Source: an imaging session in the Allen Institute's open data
# A thin band of fast-motion cells in mouse visual cortex, above a sheet that fast motion suppresses

In this mouse's primary visual cortex (V1), the reaction to fast motion changed sharply across 39 micrometres of depth. At 244 µm below the surface, about one neuron in seven preferred stripes moving at 200 to 375 degrees per second. At 283 µm almost none did, and more than half fell below their grey-screen activity, against a third just above. Running widened the difference, strengthening the upper cells' response to the fastest motion while the lower cells stayed suppressed by it.

The column also had two ways of beginning to see. When the mouse ran, a strong, slow stimulus excited it at once. When the mouse sat still, the same stimulus made it pause for a fifth of a second and then ring at about 5 Hz. All of this comes from one hour in one animal, and the mechanisms offered are interpretations.

## The circuit and the experiment

Signals from the eye pass through the thalamus and enter V1 mainly in layer 4 and the bottom of layer 3. Layers 2 and 3 process them further and pass them to other visual areas. Layer 1, at the surface, holds a sparse population of inhibitory neurons. Local inhibition and the animal's state shape what gets through at each step.

The mouse, a five-month-old male, made the calcium indicator jGCaMP8s in excitatory and inhibitory neurons alike, tethered to ribosomes to concentrate it in cell bodies. A two-photon microscope followed 2,303 neurons in eight stacked planes, each 400 µm wide, about 11 times a second. Activity is given as the percentage change in fluorescence (% ΔF/F), an indirect measure of firing.

The top plane, at 52 µm, had the sparse look of layer 1. The planes from 92 to 206 µm probably lay in layers 2 and 3. Cells were most crowded at 244 and 283 µm, probably near the layer 3 border and in layer 4. At 321 µm they were larger and sparser again. These layer names are inferred from appearance and depth alone.

The head-fixed mouse had no task and was free to run on a disc. It saw 1,093 drifting gratings in eight directions, each lasting two seconds with one second of grey between, plus 27 blank trials and a six-minute grey interval. Two blocks varied contrast from 5 to 80% at a drift rate of 1 Hz. Two varied drift rate from 1 to 15 Hz, or 25 to 375 degrees per second, at 80% contrast. Stripe width never changed, so faster motion also meant faster flicker at each point.

The mouse was still on 707 trials and ran on 314, in a few long episodes, so the effects of running include those of the arousal that accompanies it. The logged stimulus times lagged the neural responses by one second. Times here are corrected for that, which leaves absolute latencies uncertain by a few tens of milliseconds.

The familiar properties of V1 were present. For strong, slow gratings, direction explained more than a tenth of the trial-to-trial variance in 72% of neurons. Even at 5% contrast, the population identified the direction on 90% of held-out still trials and 98% of running trials.

## Fast cells gather in a narrow band

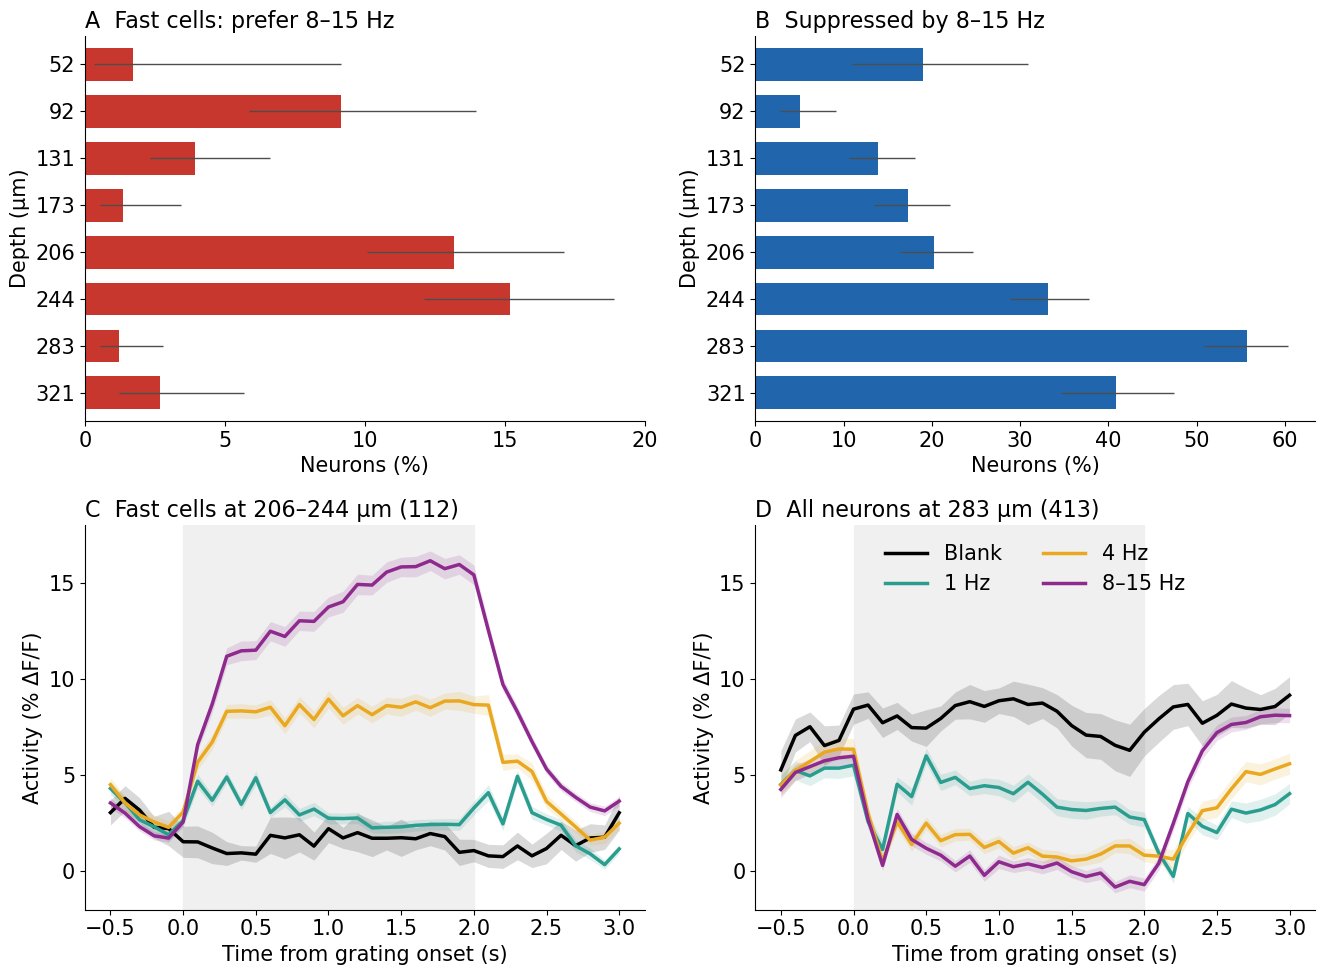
A "fast cell" here is one that, averaged over directions in the still mouse, was significantly more active at 8–15 Hz than both at 1–2 Hz and on blank trials. Fast cells made up 13% of neurons at 206 µm and 15% at 244 µm. In the planes immediately above and below they made up only 1.4% and 1.2% (panel A). A second group, 9% of neurons, lay at the top of layer 2. Shuffled trials produced fewer than 0.1%.

The 112 fast cells of the main band barely noticed slow motion. They averaged 1.5% ΔF/F on blank trials, 3.1% at 1 Hz and 13.8% at both 8 and 15 Hz, and their signal kept climbing throughout a fast grating (panel C). Of 103 such cells identified in the first drift-rate block, 102 still favoured fast motion half an hour later.

The band appeared in all four quadrants of the field, among equally noisy cells, and after full subtraction of the surrounding fluorescence. Fast cells in its two planes lay above one another no more often than chance, so they were different neurons. The edges do soften under a looser definition. The single best stimulus was a fast one for 34–38% of cells in the band, against 20% just above and 11% just below.

Fast cells signalled the axis of motion better than its direction. In the well-tuned ones, the opposite direction evoked a median 61% of the preferred response, compared with 13% in their slow-preferring neighbours. This may belong to the stimulus more than to the cell, because other neurons that responded at 8–15 Hz were about as ambivalent.

One plausible explanation is that a fast, transient stream from the thalamus ends preferentially near the border of layers 3 and 4. Another is that a distinct cell type lives there. Neither inputs nor cell types were identified here.

## Just below, fast motion turns the population down

The neurons at 283 µm were active in front of a grey screen, averaging 7.9% ΔF/F on blank trials. In the still mouse, slow gratings lowered this to about 4% and fast gratings to 0.4% (panel D above). Fast gratings significantly suppressed 56% of these cells and excited 3%. The sheet was the peak of a gradient: the suppressed share grew from 5% at 92 µm to 33% at 244 µm, and eased to 41% at 321 µm (panel B).

The suppression was quick and indiscriminate. It was half developed about 0.1 s after onset, even during running, when slow gratings caused no initial dip. At rest, 68% of the cells fell below their blank level for all eight directions. The sheet could still see: a fifth of its neurons were significantly driven by some direction at 1 Hz, against 6% at 8–15 Hz.

Blank trials were few, and the sheet was less active in the long grey interval, at about 5% ΔF/F. Even against that level, 65% of its cells were suppressed. After full subtraction of surrounding fluorescence the share below blank was 42%, still the highest of any depth.

One candidate mechanism is feedforward inhibition. If inhibitory neurons follow rapid input better than the excitatory cells they contact, fast gratings would deliver inhibition with little excitation to offset it. A withdrawal of steady thalamic drive would look the same in calcium.

Whether the fast cells above contribute remains open. Across repeats of the same grating, their activity was barely related to the sheet's (correlation −0.12), but the sheet closely followed fluctuations shared by the rest of the column. With those set aside, the correlation lay between −0.2 and −0.5. That would fit either suppression by the fast cells or a common input with opposite effects on the two.

## At rest, the column pauses before it responds

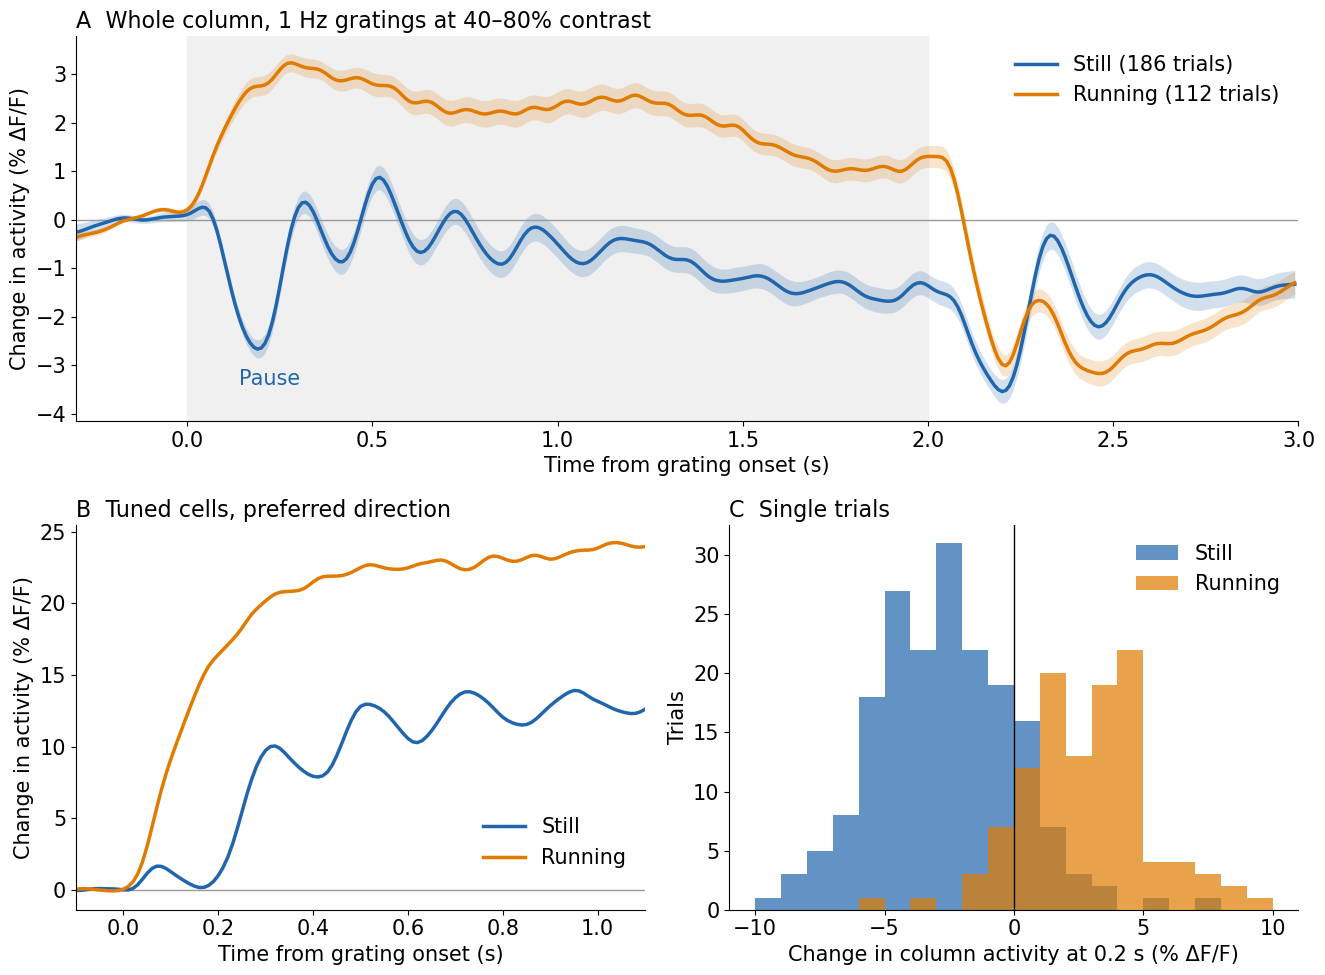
In the still mouse, a strong 1 Hz grating produced a small initial blip and then a fall in activity at every depth. At 0.2 s the population was 2.6% ΔF/F below its starting level. It fell on 84% of 186 trials, and 51% of neurons dipped significantly while 2% rose. Activity then rebounded in waves that peaked at 0.31, 0.52, 0.73, 0.94 and 1.16 s, a rhythm of about 4.7 Hz (panel A).

During running the same gratings raised activity by 2.8% ΔF/F at that moment, and only 11% of 112 trials showed a fall (panel C). Light leaking from the screen could not reverse sign with behaviour in this way.

The pause held back even the cells that the stimulus suited best. Among 959 direction-tuned neurons, the response to the preferred direction reached half its plateau at 0.13 s during running and at 0.26 s at rest (panel B). At rest it climbed in steps, one for each early wave. A single snapshot of the population at 0.2 s gave the correct direction on 94% of running trials and 57% of still trials. By 0.5 s both were at least 99%. For these strong stimuli, stillness cost time and left final accuracy intact.

The timing probably came from the circuit, since the trough fell at 0.18–0.20 s whatever the drift rate. The pause was absent on blanks and at 5% contrast, and fully developed at 20%. It did not need prolonged rest, because it was back at most of its depth within five seconds of the mouse stopping. Running did not abolish every such dip, however. The disappearance of a grating caused one in both states.

Electrical recordings have shown that visual stimuli evoke 3–5 Hz oscillations that reduce the responsiveness of V1 neurons (Einstein and colleagues, 2017). The rhythm has been tied to the loop between thalamus and cortex (Nestvogel and McCormick, 2022). Locomotion damps such oscillations and lets tuning emerge sooner (Horrocks and colleagues, 2024). The pause seen here is probably the first inhibitory phase of that rhythm. This session shows it reaching from layer 1 to the deepest plane and doubling the rise time of tuned cells.

## Running quiets many cells at the top of layer 2 and excites deeper ones

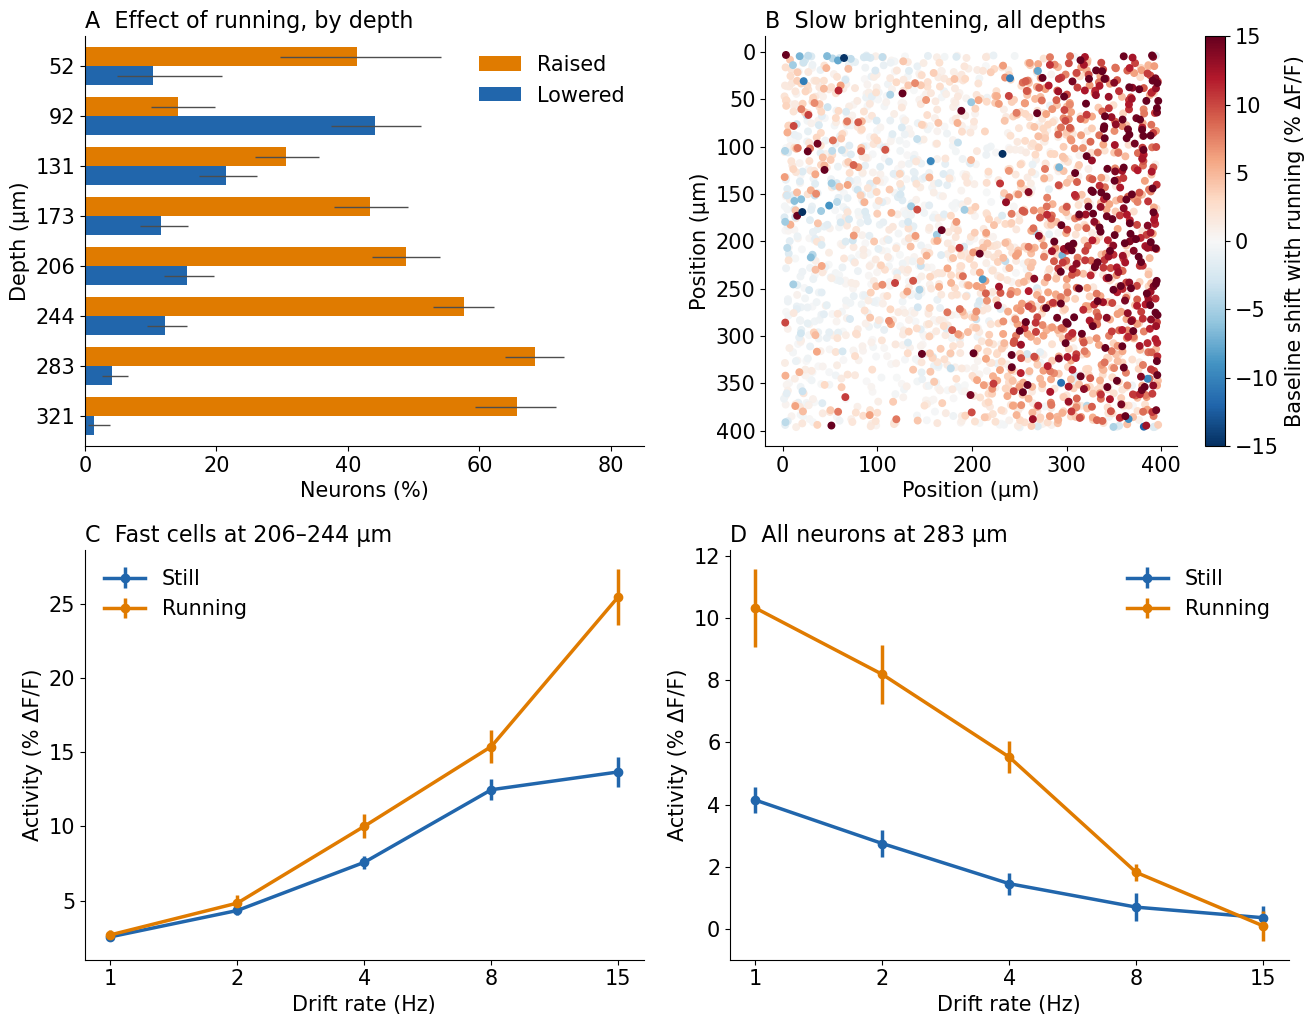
During the contrast blocks, running raised the activity of 49% of neurons and lowered that of 14%, where chance would give 2.5% each. A cell's reaction was a stable trait, correlating at 0.83 between blocks half an hour apart.

Below layer 1, the balance shifted steadily with depth (panel A). At 92 µm, running lowered 44% of neurons and raised only 14%, although the plane's mean activity barely changed. The balance had reversed by 131 µm, and at 283 µm running raised 69% and lowered 4%. Layer 1 leaned towards excitation, but clearly so only once slow baseline shifts were excluded.

A reasonable guess is that deeper cells inherit a stronger thalamic drive during running, while cells at the top of layer 2 receive more of the inhibition that running also recruits. The boost may depend on visual input. Early in the only bout on the grey screen, a slow and halting one, most cells above the deepest plane became less active, though they recovered as it went on.

One apparent running signal was probably not neural. Some cells seemed to accumulate running over about 30 seconds and let it fade as slowly. They lay along one side of the field at nearly every depth, and the tissue around them brightened too (panel B). Baseline fluorescence rose by about 8% in that strip and by 0.3% on the opposite side. The cell counts above exclude slow baseline shifts, and the unaffected half of the field showed the same depth gradient without any correction.

A narrowing blood vessel overhead could cause such brightening, since blood is known to alter two-photon signals (Yogesh and colleagues, 2025). Vessels in the brain's outer membrane are known to constrict during locomotion, but those on the cortical surface widen, and no vessel was measured here.

The column gave little warning of movement. Across 31 starts, many after only a brief stop, 21% of neurons changed their activity just after the disc began to turn. Only 0.4% did so in the preceding second, no more than chance.

## Running boosts the fast cells and releases the sheet only at slow speeds

Running did not apply one gain to the whole column. In the fast cells it nearly doubled activity at 15 Hz, from 13.7 to 25.5% ΔF/F, and left activity at 1 Hz unchanged (panel C above). The sheet at 283 µm did the reverse. Running raised its activity at 1 Hz from 4.1 to 10.3% ΔF/F, but at 15 Hz it stayed near zero in both states (panel D).

The two increases differed in kind. The fast cells rose far above their grey-screen level, whereas the sheet only reached its own, about 11% ΔF/F on the six blank trials during running. Slow gratings thus lowered the sheet's average activity at rest and ceased to do so when the mouse ran.

The drift-rate comparisons come from the final block, with only 15 running trials at the fastest rate and seven at the slowest. The fast cells' gain nevertheless appeared in all seven directions that could be compared, and the sheet's rise recurred over 54 running trials in the contrast blocks. Both held in the half of the field free of slow brightening, at about 1.6-fold and 1.8-fold. There too the sheet's activity at 1 Hz matched its blank level during running, at about 8% ΔF/F.

Locomotion is known to enhance thalamic responses to high temporal frequencies, particularly in certain cell types (Aydın and colleagues, 2018). The fast band could be a cortical recipient of that boost, which would be useful when the animal's own movement sweeps images across the retina. The sheet's behaviour suggests that whatever suppresses it during fast motion is strong enough to cancel any extra drive from running.

## Contrast changes which cells are active more than the total

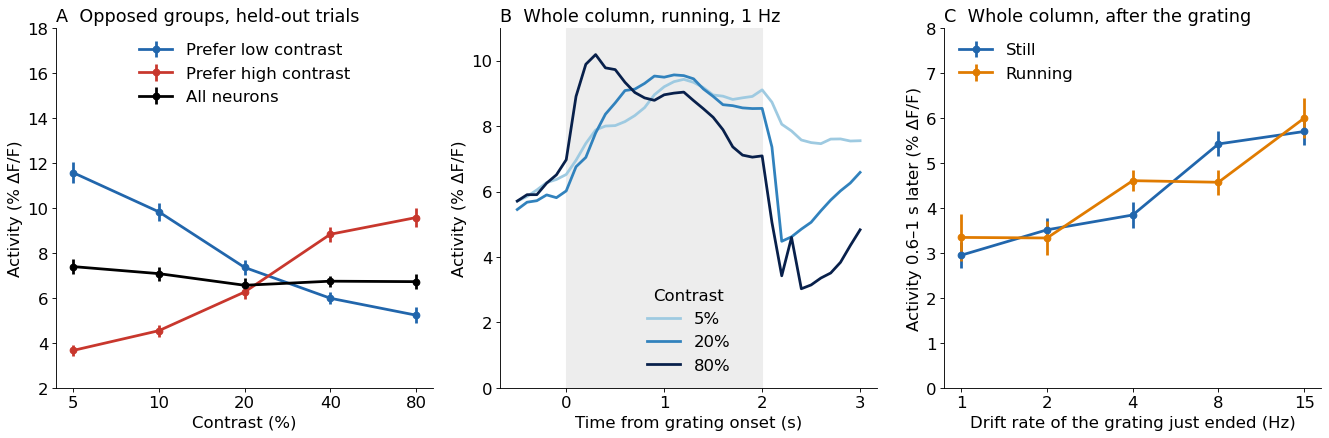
A sixteenfold increase in contrast did not increase the column's average activity. During running, the mean stayed between 8.4 and 8.9% ΔF/F at all five contrasts. At rest it fell, from 5.1 to 3.5%.

Two opposed groups lay beneath that average (panel A). Averaged over directions, 23% of neurons were more active at high contrast and 35% at low contrast, although during running the groups were about equal in size. At least 94% of the cells assigned to either group in the first contrast block kept their preference in the second. Tuned cells still behaved conventionally for their own direction, with activity rising from 12 to 29% ΔF/F across the contrast range during running. Their gains were offset by losses in many other cells. This fits normalisation, in which inhibition grows in step with the total drive.

Layer 1 leaned furthest towards faint stimuli: 34 of its 58 cells favoured low contrast and six favoured high. They resemble the VIP class of inhibitory neurons, which respond to weak gratings and are suppressed by strong ones (Millman and colleagues, 2020), though their identity is unknown and most layer 1 neurons belong to other classes.

That study found excitatory cells increasingly preferring high contrast with depth. Here the low-contrast group grew from 27% at 92 µm to 49% at 321 µm. The difference may be one of definition. At rest, the deep members of this group were at least as active on blank trials as at 5% contrast, so they are best described as suppressed by contrast.

## Activity stays low after slow gratings and springs back after fast ones

The flat average also hid changes over time. During running, an 80% grating drove the column to 9.9% ΔF/F in the first half second, and activity sank to 7.3% by the end. During a 5% grating it climbed slowly from 7.8 to 8.9%, perhaps partly in recovery from the previous grating (panel B above).

Strong, slow gratings then left the column quieter than faint ones did. At rest, activity 0.6–1 s after the grating ended was 6.4% ΔF/F following 5% contrast and 2.5% following 80%. Across states, 54% of neurons showed this difference and 3% the opposite. Drift rate mattered about as much as contrast. Activity was 2.9% ΔF/F after 1 Hz and 5.7% after 15 Hz (panel C), close to the 5.8% after a blank. The sheet at 283 µm thus recovered sooner from the stimulus that had suppressed it more.

Against blank trials, this looks like a depression left by slow gratings. In the long grey interval, however, the resting column averaged only 3.1% ΔF/F. The higher levels may therefore be partly a rebound from stimulation, which strong, slow gratings delay.

Fatigue of the cells that had just fired is an unlikely full explanation. Tuned cells were also quieter after strong gratings at right angles to their preference, which had hardly driven them. Repeating a cell's preferred direction did not weaken its next response either, although lingering calcium could hide a small loss. The difference more probably lies in a shared input or in slow inhibition. One guess is that slow stripes, which dwell longer on each patch of retina, adapt the early visual pathway more.

None of this accumulated over the hour. At rest, tuned cells' advantage for their preferred over the perpendicular direction was 13.0, 13.1, 13.9 and 13.4% ΔF/F in the four successive blocks. The fast cells responded about equally in both of their blocks, and the onset pause was present in all four. Over this hour, the column's activity depended far more on the last few seconds of vision and on the animal's movement than on how long the mouse had been watching.

